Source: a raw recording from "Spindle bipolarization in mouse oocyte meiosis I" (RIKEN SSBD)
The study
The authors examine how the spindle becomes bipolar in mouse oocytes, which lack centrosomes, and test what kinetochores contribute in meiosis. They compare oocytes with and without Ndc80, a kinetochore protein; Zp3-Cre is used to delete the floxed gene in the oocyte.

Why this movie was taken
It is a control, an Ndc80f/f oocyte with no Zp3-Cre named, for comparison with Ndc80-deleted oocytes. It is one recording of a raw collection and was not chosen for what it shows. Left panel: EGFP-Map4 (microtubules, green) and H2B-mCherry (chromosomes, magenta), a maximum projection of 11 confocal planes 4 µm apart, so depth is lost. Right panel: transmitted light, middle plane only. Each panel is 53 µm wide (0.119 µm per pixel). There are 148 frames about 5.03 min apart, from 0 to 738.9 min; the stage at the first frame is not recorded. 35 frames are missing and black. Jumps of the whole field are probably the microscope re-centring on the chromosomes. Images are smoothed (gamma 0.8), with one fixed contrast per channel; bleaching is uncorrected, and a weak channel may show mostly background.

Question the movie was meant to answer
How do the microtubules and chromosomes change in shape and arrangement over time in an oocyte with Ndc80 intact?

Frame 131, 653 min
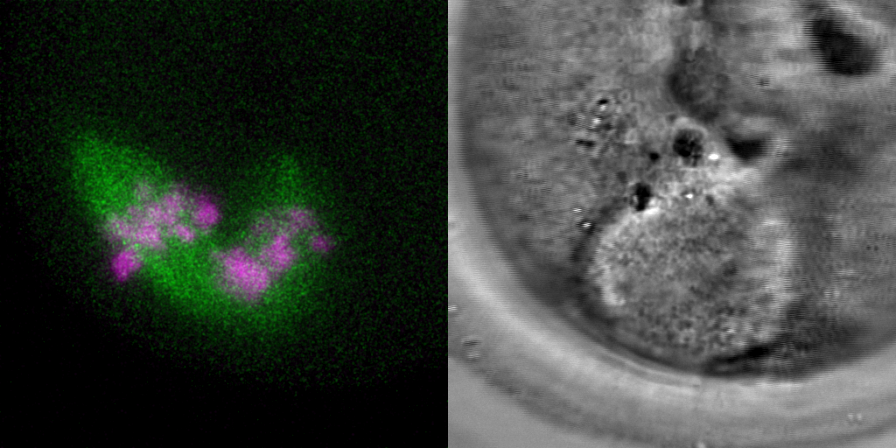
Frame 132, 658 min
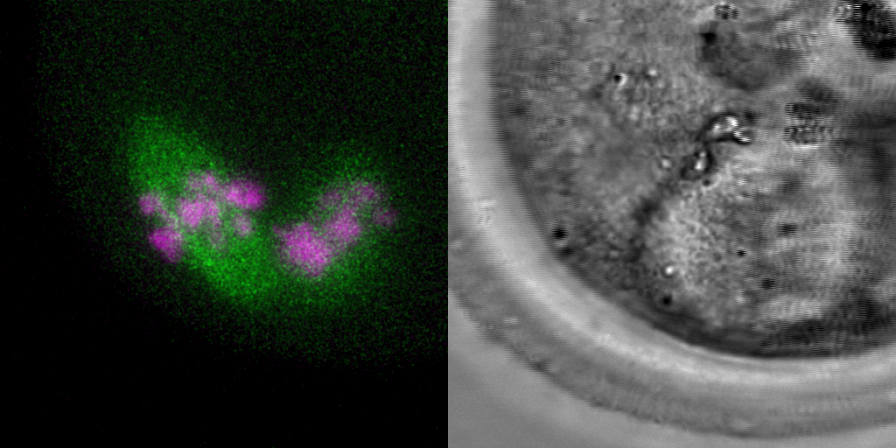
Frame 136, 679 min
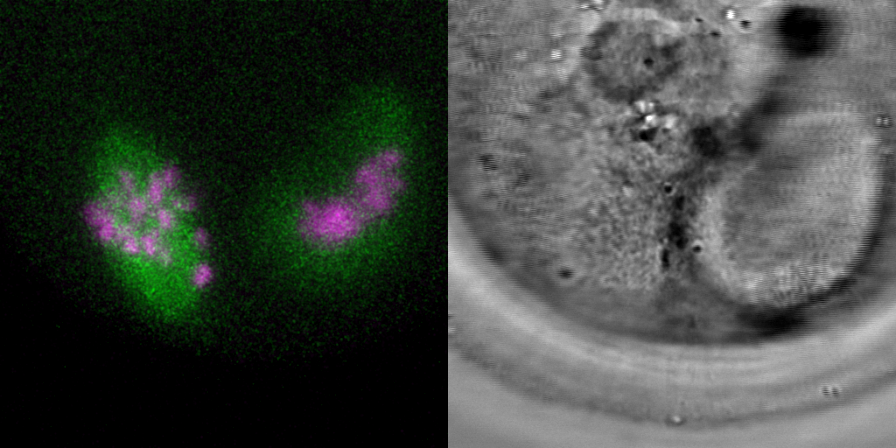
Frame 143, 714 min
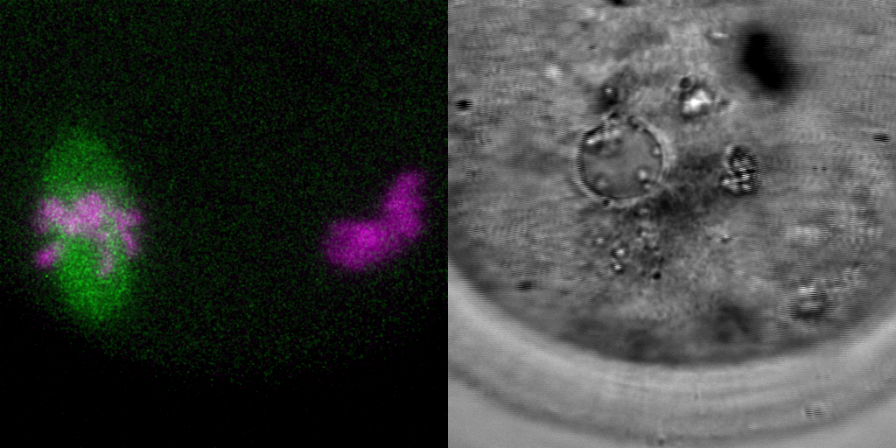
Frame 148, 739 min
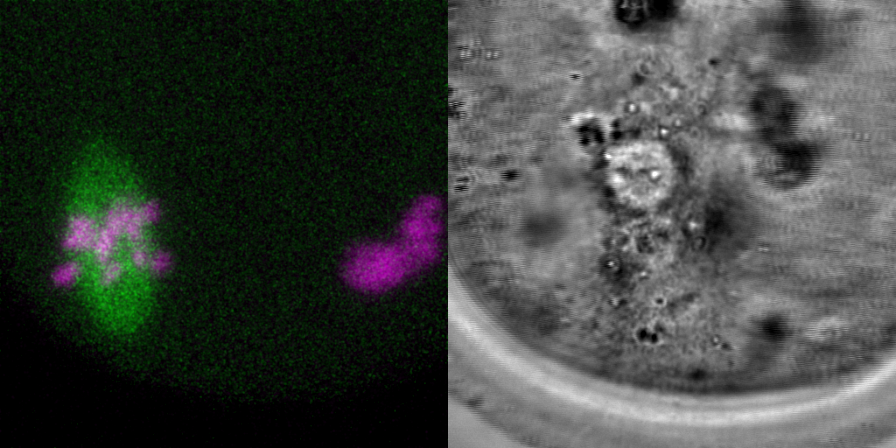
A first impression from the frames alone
The polar body loses its soluble EGFP-Map4 within one interval while its chromosomes stay condensed. Seen: EGFP-Map4 is elongated along the polar-body chromosomes at 679 min, fills an even sphere about 22 µm across at 684 min (notes), and is at oocyte-cytoplasm level by 689 min. H2B-mCherry stays in view as a bent clump to 739 min. Transmitted light there changes from a clear round outline to oocyte-like cytoplasm with no debris. Inference: either the polar body lysed, or it fused back through a bridge that never abscised, since EGFP-Map4 reached the bridge until about 583-588 min. A focal shift cannot easily remove EGFP-Map4 from a projection that still holds the chromosomes. The loss of microtubule organization one frame before the content is lost suggests a staged failure, such as swelling and depolymerization before rupture. Phototoxicity is a simple alternative.

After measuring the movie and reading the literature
First polar body bursts, leaving its chromosomes behind
In the one control mouse egg cell filmed, the small sister cell (polar body) lost its soluble microtubule marker and its visible outline within five minutes and left a still clump of chromosomes, which is most simply this polar body bursting; the bursting itself was not tested with a membrane marker.

What is untested comes first. There is no membrane marker, no dye and no raw z plane, so rupture is inferred, and the event is 1 of 1 polar body. The expected rise of oocyte EGFP after fusion, about 2 units, cannot be measured against a scatter of 24-39.

What is seen is clear. At 679 min EGFP-Map4 in the polar body is still elongated along the chromosomes; at 684 min it fills a sphere 21-22.6 um across; at 689 min it is gone. The three frames are consecutive and intact. EGFP above oocyte level falls from 2815 units to 1, and the dark refractive ring goes in the same interval. The H2B clump and the oocyte spindle remain, so focus, bleaching and display are very unlikely. Maximum projection could not by itself remove one channel and leave the other, nor erase the outline in transmitted light, which is a single plane. It does hide whether the clump ends inside or outside the oocyte, and it makes the EGFP totals only approximate.

The first reader's sequence needs correcting. Microtubule order fades over about 35 min: peak EGFP falls from 404 to 212 between frames 130 and 137, not quite steadily. The total falls about 17% from frame 130 but shows no trend over 132-137, so slow leakage is not excluded. Swelling is not shown. The chromosomes soften after the loss: texture -24% and H2B -8.4%, against -7.9% and -3.8% in the oocyte plate, neither clear there.

Lysis is the best explanation, at about 82%. The clump gathers no EGFP-Map4 for 50 min and moves nearly as a block, texture correlation 0.67-0.81 against 0.24-0.55 for the oocyte plate. But it was almost as rigid before the loss (0.51-0.82), and lone chromosomes in other live oocytes also lack EGFP-Map4. Fusion through an old bridge therefore keeps about 15%. The cause of death, natural or light-induced, is untested.

None of the 4 other movies shows the event, and none is a fair replicate; in L18 some extruded chromosomes lack EGFP but others keep it.

The passages read in the source paper do not treat polar-body fate. The nearest paper opened, PMC3179692, says polar bodies are destined for degeneration. What is left as new is only the order and timing in one cell, an example of an expected death.

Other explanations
1) Fusion back into the oocyte through an unsealed bridge, about 15%. For: contents and outline vanish together without debris, and EGFP reached the bridge until about 583-588 min. Against: about 100 min separate the last bridge signal from the loss; about 20 chromosomes in MII cytoplasm would be expected to collect microtubules and rearrange, and did not in 50 min. This is moderate evidence only, because isolated chromosomes in other live oocytes carry no EGFP-Map4 either (other2 and other5). The decisive test, a rise in oocyte EGFP, cannot be run: a 22-um sphere is about 2.5% of an oocyte assumed 75 um wide, so about 2 units are expected, and the reading wanders 24-39 between frames.
2) Focus or sampling loss, about 2%: H2B and the oocyte spindle are kept in the same projections.
3) Bleaching, display or bad frame, under 1%: oocyte spindle unchanged, loss persistent.
4) Phototoxicity is a possible cause of lysis, untested; there is no lower-dose movie.

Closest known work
PMC3179692 (opened) is nearest: it calls mouse polar bodies 'designed for apoptosis' and 'destined for degeneration'. Same: death is the expected fate. Different: the passages read give no live record of marker loss or rupture. Left as new: only the order and timing of events in one polar body. PMC7253481 (opened): source; no polar-body fate in the passages read. PMC9337984 (not opened, abstract): second polar body may exchange products with the zygote; a different polar body. Early degeneration of the mouse first polar body is recalled as established knowledge; ten searches found no open paper with this time course.

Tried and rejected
Oocyte EGFP rise as a fusion test: too small for the scatter. Excess in a fixed 22-um disk: contaminated by the oocyte spindle before frame 136, so its fall from 4765 to 2422 was discarded for a half-plane measure. Whole-image clump registration (0.92-0.99 against 0.68-0.85): favours a compact clump, so repeated on texture alone. H2B change without control: repeated with the oocyte plate as control. Leakage before rupture: neither shown nor excluded. Swelling: not shown. Missing EGFP on the clump as proof against fusion: weakened by control chromosomes that also lack it.

